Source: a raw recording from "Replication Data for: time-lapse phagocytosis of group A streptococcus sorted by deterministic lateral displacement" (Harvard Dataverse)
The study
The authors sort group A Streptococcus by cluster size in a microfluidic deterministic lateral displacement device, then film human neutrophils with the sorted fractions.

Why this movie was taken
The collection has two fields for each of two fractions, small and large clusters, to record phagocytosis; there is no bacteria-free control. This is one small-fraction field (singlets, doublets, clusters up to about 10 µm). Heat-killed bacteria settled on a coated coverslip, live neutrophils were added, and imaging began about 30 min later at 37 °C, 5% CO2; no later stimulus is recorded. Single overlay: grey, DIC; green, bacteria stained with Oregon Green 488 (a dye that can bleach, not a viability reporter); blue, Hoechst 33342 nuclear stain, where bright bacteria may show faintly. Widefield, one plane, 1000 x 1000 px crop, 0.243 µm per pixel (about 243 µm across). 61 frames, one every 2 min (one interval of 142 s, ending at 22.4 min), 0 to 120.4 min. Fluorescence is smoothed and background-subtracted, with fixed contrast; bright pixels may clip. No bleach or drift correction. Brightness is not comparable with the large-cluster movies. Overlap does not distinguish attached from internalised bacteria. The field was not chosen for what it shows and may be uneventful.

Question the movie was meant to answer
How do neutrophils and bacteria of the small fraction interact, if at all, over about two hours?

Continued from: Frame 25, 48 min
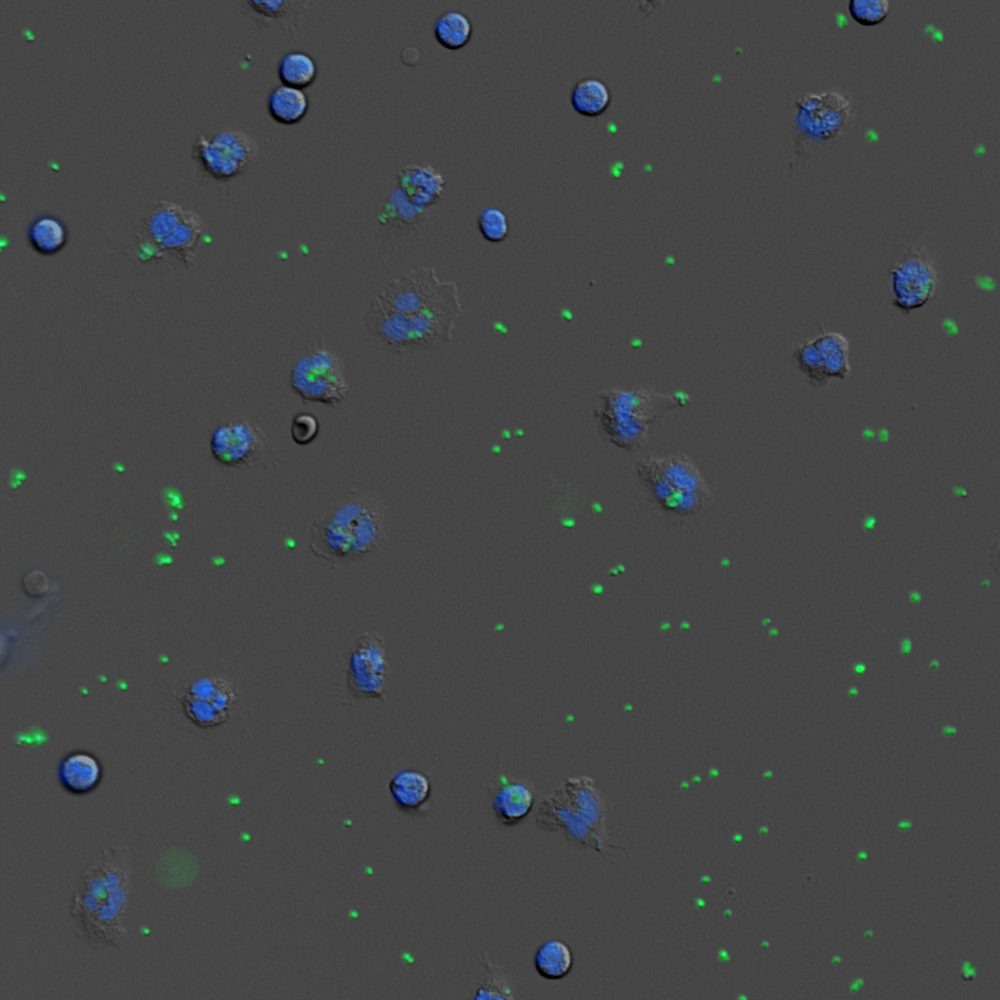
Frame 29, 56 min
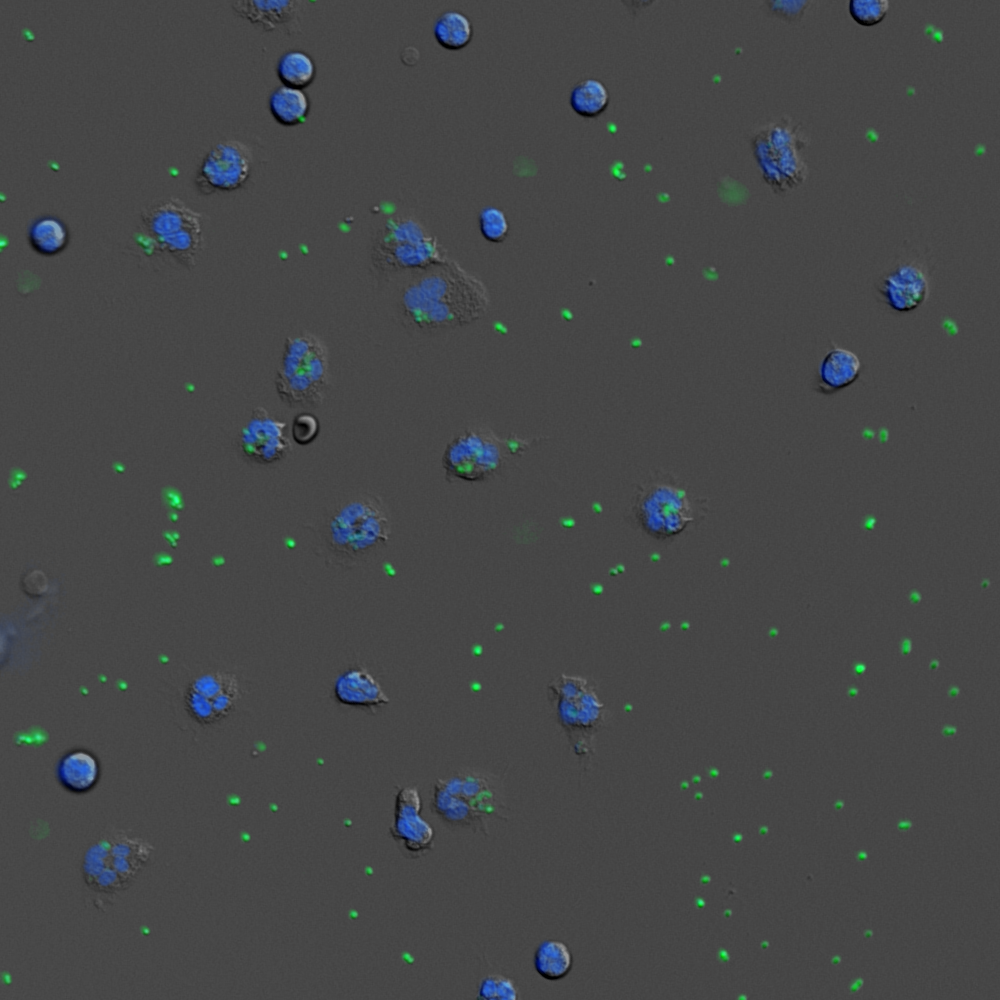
The crawling neutrophils are still capturing by contact, and one with no clear cargo now probably makes a capture. That cell rounds up by 52 min with a thin tail, crawls toward a single bacterium, and has Oregon Green signal at its leading edge at 54 min; by 56 min its body covers the site. Low uptake can therefore reflect missed encounters as well as poor phagocytic ability.

The long-tailed cell contracts, turns and extends a new front. It reaches three scattered bacteria at 54 min and has cleared them by 56 min, with signal near its nucleus. Its tail cargo still follows, so front capture continues despite persistent, probably external, rear cargo.

A previously round neutrophil polarises at 52 min, rounds at 54 min and bulges again at 56 min without clear cargo, as if its actomyosin polarity is not yet stable. About nine cells remain smooth and round. A bacterium rests against one from about 52 min without visible response, so contact does not promptly activate every cell. New bacteria continue to settle.

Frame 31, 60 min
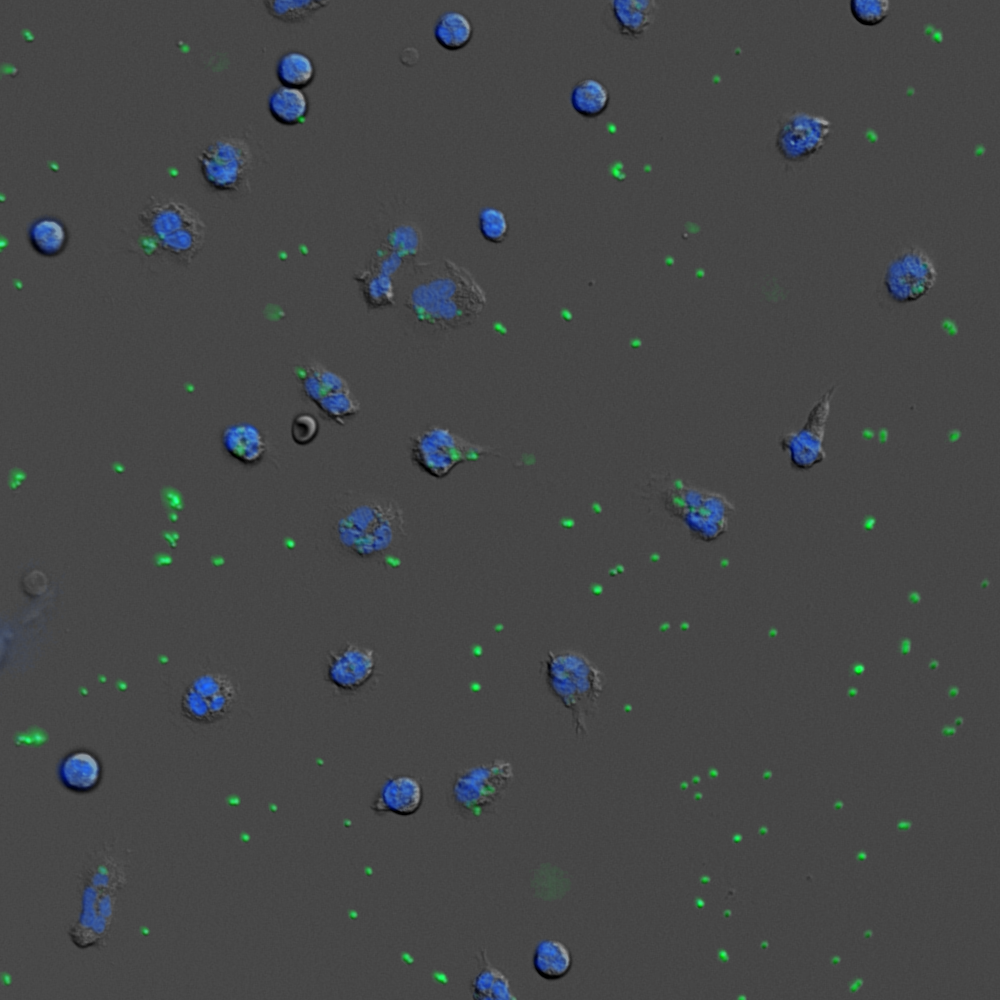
The long-tailed neutrophil now seems to be losing part of its rear cargo. At 58 min bacteria lie along its thin tail; by 60 min the body has advanced, keeping signal at its rear, while the outermost spot stays behind, out of focus. It was probably surface-bound and has been shed, or still hangs from an unseen retraction fibre.

Beside the large spread cell, a neutrophil has become strongly stretched by 60 min, its nuclear lobes strung along a narrow cell body as it skirts its neighbour. Segmented neutrophil nuclei are known to deform readily, which probably helps here.

A neutrophil that crawled early and then kept rounding up regains lasting polarity: it crawls about 20 µm, ending with a long tail but no clear cargo. Rounding up therefore does not end a cell's motility. Several loaded cells contract or elongate yet keep their Oregon Green signal, again favouring secure uptake.

Nine cells remain round, one still touching its bacterium. Some free clumps again vanish with no crawler over them, so loose bacteria still confound clearance.

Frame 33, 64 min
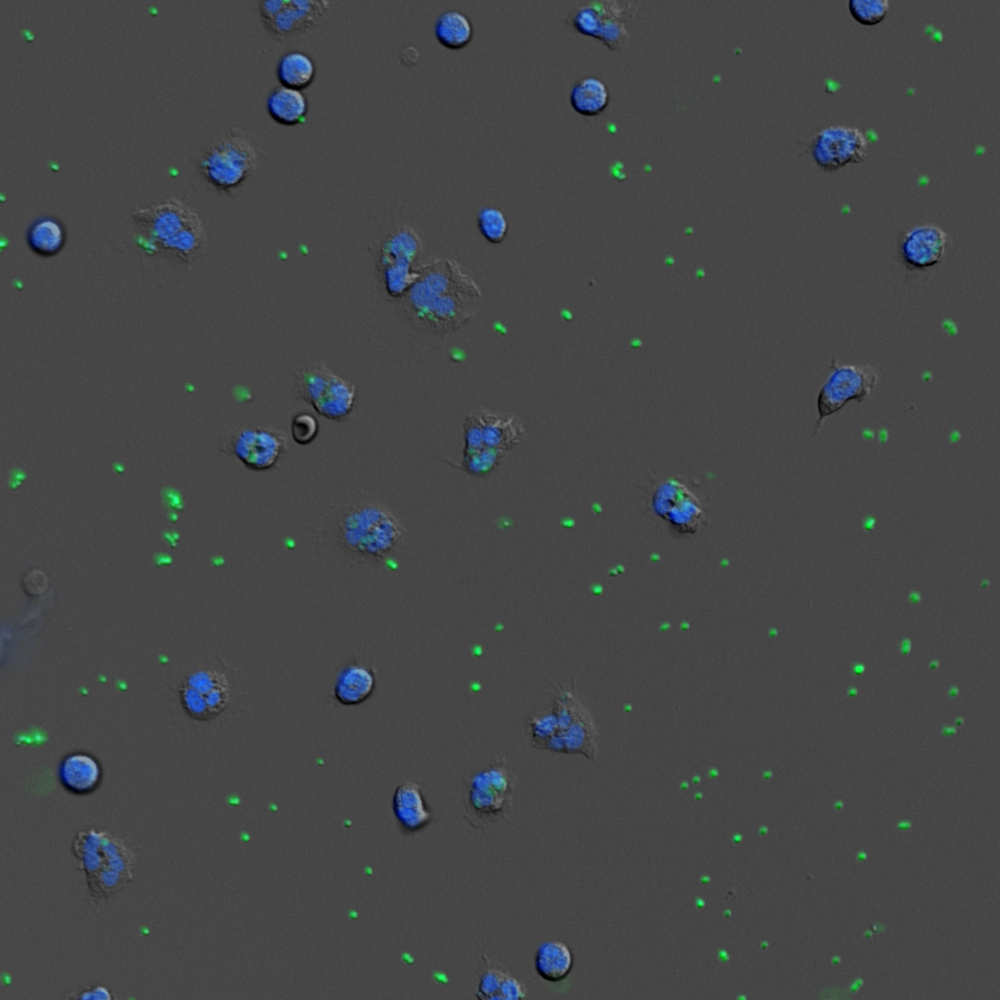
The neutrophils spend this interval repolarising, and I see no completed capture. The long-tailed cell draws in its tail by 62 min, and the tail cargo ends up beside its nuclear lobes. By 64 min it opens a broad ruffled front roughly on the former tail side. Rear cargo is therefore not simply doomed to be shed, though it may still be external. The out-of-focus spot I called probably shed has gone, so it could have been pulled in or drifted away.

A tailed neutrophil without clear cargo also reverses: it contracts at 62 min, then crawls about 15 µm back past its old tail and forms a new one behind. Actin protrusion and myosin contraction have probably swapped ends.

The strongly stretched cell is compact again by 62 min, then stretches once more beside its neighbour by 64 min, so its nuclear deformation is quickly reversible and repeatable. Two cells without obvious cargo bulge, then become compact, still unstable in polarity.

Two crawlers have bacteria at their margin without yet taking them: one has kept a pair there since about 60 min, and another touches one at 64 min. Nine cells stay round, while new clusters keep settling.

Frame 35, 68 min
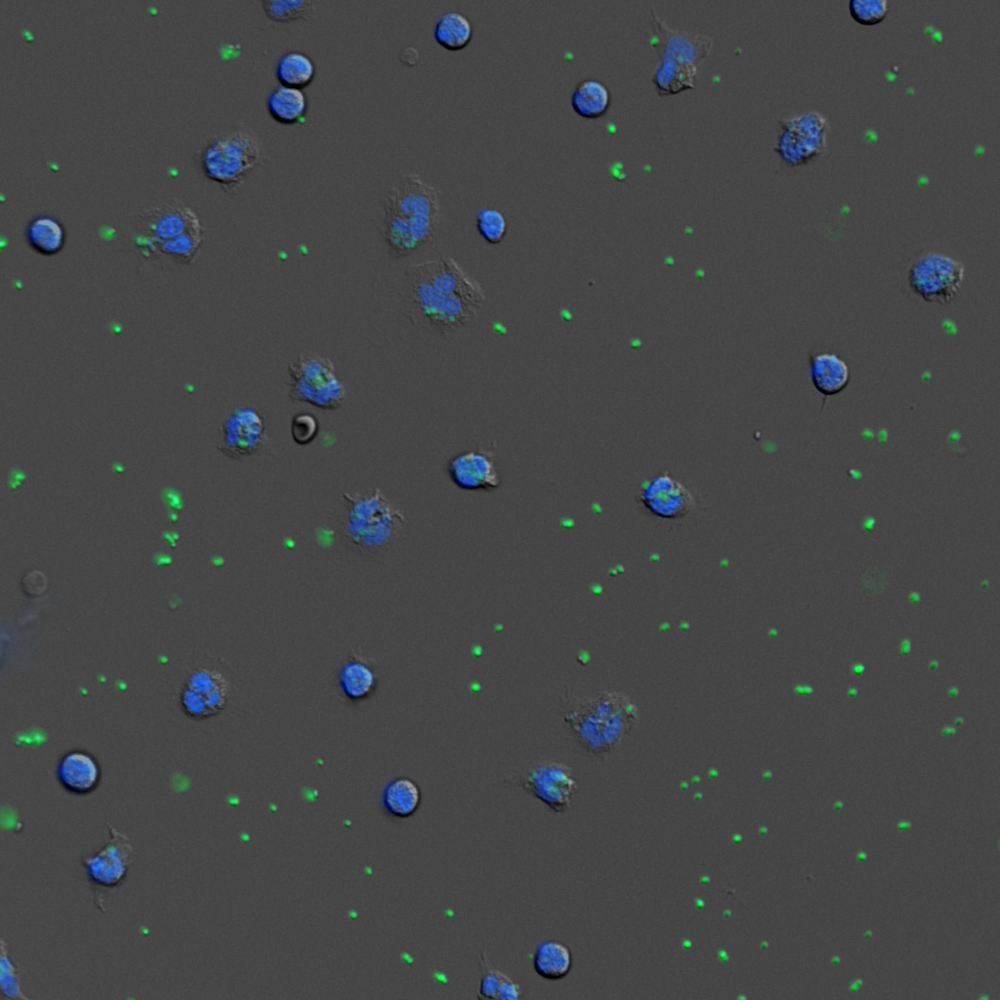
The neutrophils show that the same touch can end in capture or escape. Two crawlers had a bacterium at their edge at 64 min. One, in the middle of the field, draws its bacterium about 4 µm inward by 66 min, and by 68 min the spot is gone and the cell carries faint Oregon Green signal. Receptors probably gripped it and actin-driven retraction then pulled it in, though internalisation is unproven. The other crawls away from its bacterium, which stays put, so adhesion was weak or the contact only apparent.

A third cell contracts at 66 min, respreads, and overlaps a lone bacterium at its front by 68 min. A crawler moving about 20 µm seems to tow a spot at its rear, more like surface-bound cargo.

One neutrophil without clear cargo spreads by 66 min and is smooth and round again by 68 min, so a smooth outline does not prove a cell was never activated. The other nine stay round, and new clusters keep settling.

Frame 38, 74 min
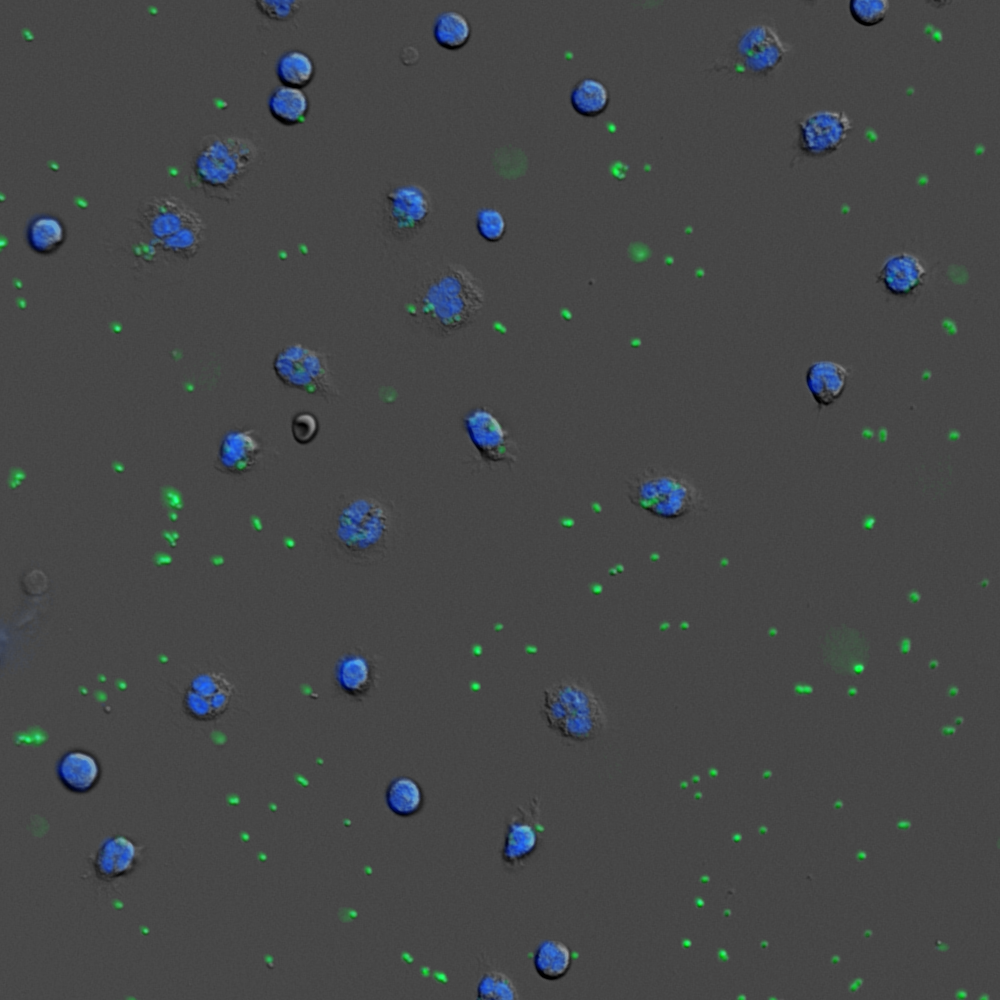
The neutrophils are still sweeping up bacteria, and one capture now looks more secure. The cell that had a bacterium at its front at 68 min shows Oregon Green signal between its nuclear lobes at 70 min, as expected if actin had wrapped the bacterium and the phagosome had been carried inward. The spot is already weaker than before capture and only faint by 74 min, while settled bacteria nearby stay bright. It may have left the focal plane, but the dye could also be quenched or oxidised inside a phagosome.

A tailed crawler travels about 20 µm, and three bacteria around its starting position are gone. At least one probably trails at its rear, perhaps still surface-bound. The crawler below the spread cell also moves on with signal in its new tail.

The neutrophil that spread and rounded up earlier repeats the cycle in place: irregular at 70 min, elongated at 72 min, smooth again at 74 min. Its contractile machinery responds, but polarity does not hold. Another unstable cell bulges as a blurred cluster touches it at 72 min, but shows no clear cargo at 74 min.

The other nine cells stay round, while free clusters continue to arrive and vanish without crawlers.

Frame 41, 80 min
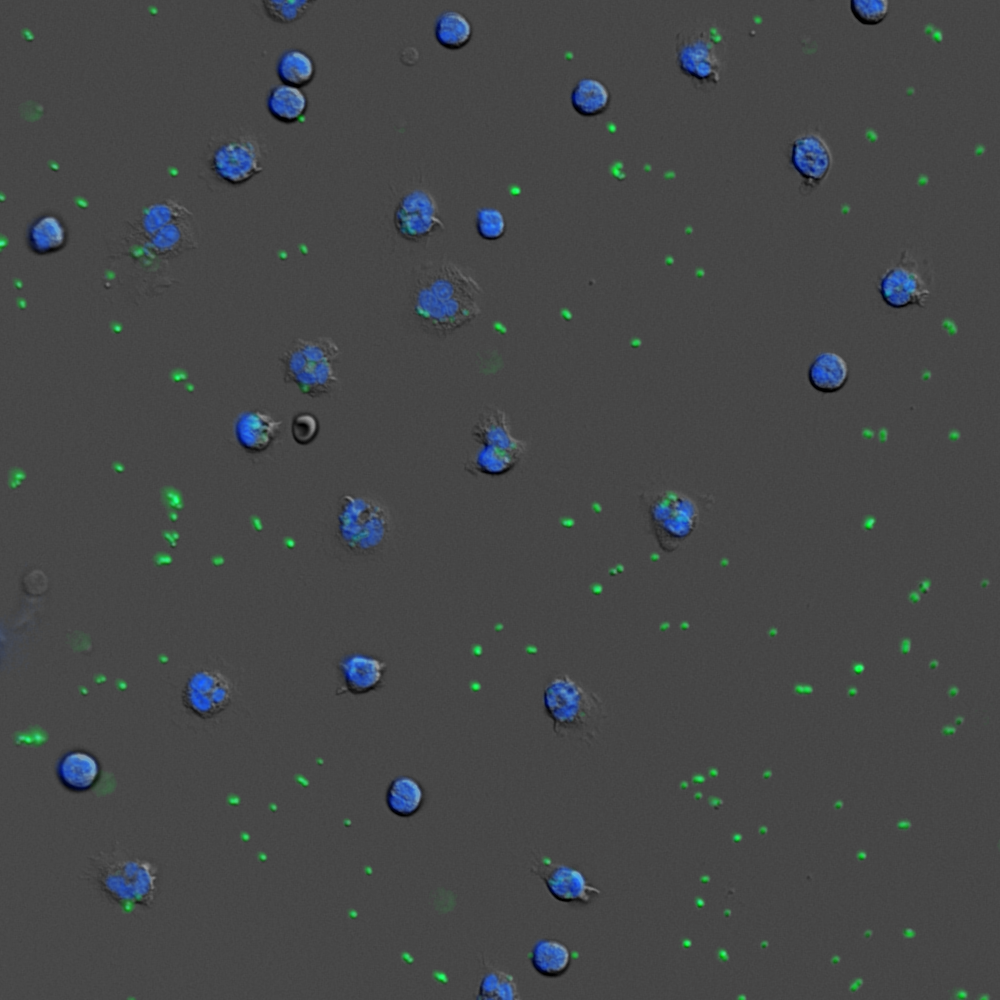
The neutrophils still take lone bacteria when they reach them, and the clearest capture is made by a crawler that moves about 10 µm toward two of them. One is gone by 78 min; the other lies at the cell's tip at 78 min and is drawn back as the cell broadens by 80 min, with Oregon Green signal at its edge. Receptors probably grip it while actin-driven retraction pulls it in, though internalisation is unproven.

The large spread cell shows that nearness is not capture. A bacterium lies just beyond its margin at 74 min and is gone by 76 min, yet the cell's older cargo beside the nucleus looks the same before and after. That bacterium was probably loosely settled and drifted off.

Rear cargo has different fates. In the cell beside the small round one, it trails at 78 min but sits against the nucleus by 80 min. Another crawler turns and stretches, still towing signal at its rear.

A tailed neutrophil without clear cargo stretches at 76 min and is smooth and round by 80 min. The cell that cycled earlier only becomes oval at 78 min, then rounds again. The other nine stay largely round, and clusters still settle.

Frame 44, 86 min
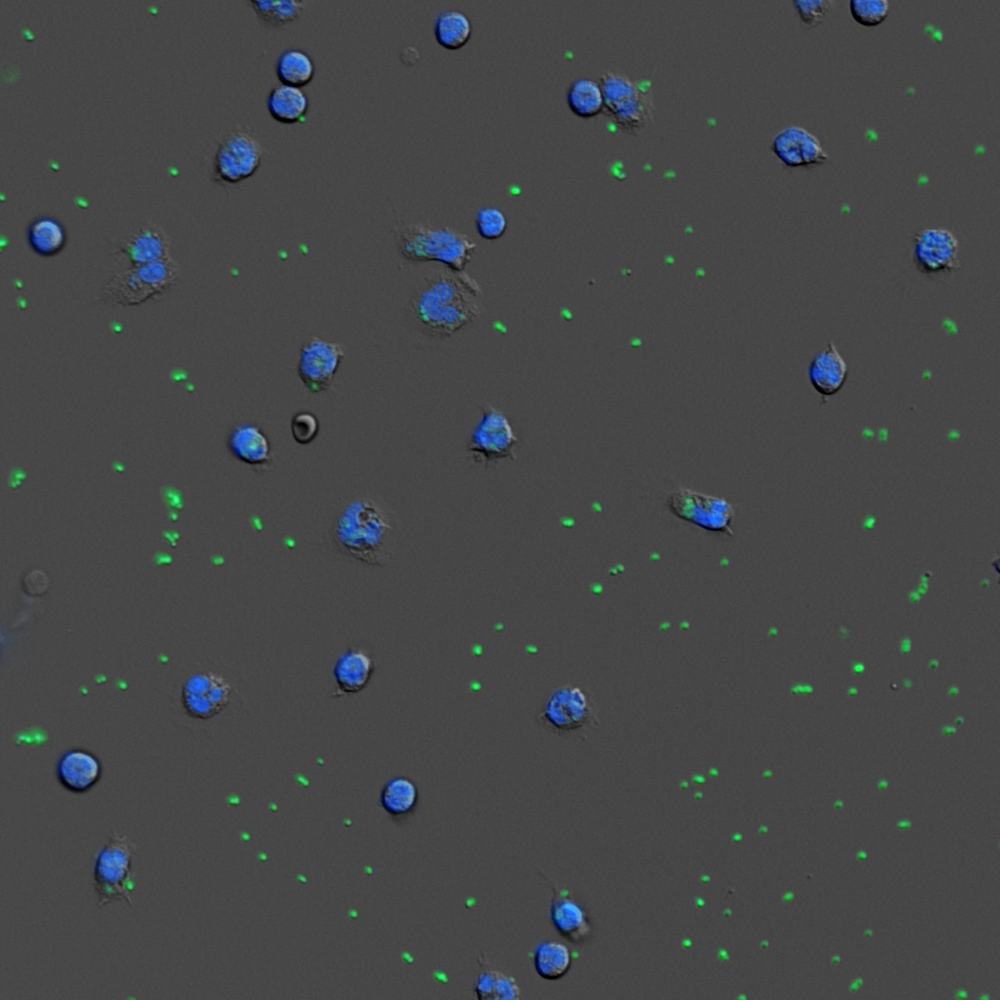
The neutrophils are mostly hauling cargo already caught, and I see no clear new capture. One spread cell has held a bacterial clump at its rear margin since early in the movie. It turns toward that side, opening a new lamella there by 82 min, and by 84-86 min Oregon Green signal lies against its nuclear lobes. The cell body has probably moved over the clump, so long-stalled edge cargo can still be drawn in, though it may not be enclosed.

Elsewhere a crawler tows a clump from its border for about 20 µm, ending against a round cell by 86 min. The clump stays peripheral, so receptors probably grip it firmly although engulfment is incomplete. Two other crawlers also keep edge or tail cargo as they contract and re-extend, one reaching another round cell. Neither round cell visibly responds, so touching a motile, bacteria-carrying neutrophil does not promptly activate it.

The neutrophil beside the red cell reaches it at 82 min, then withdraws and compacts, leaving it intact. Healthy red cells are known to resist uptake through CD47, though brief contact alone could explain this.

Another crawler meets the large spread cell by 84 min and elongates alongside it, its cargo trailing the nucleus. One cell that was round at 80 min grows pointed ends, so rounding was reversible.

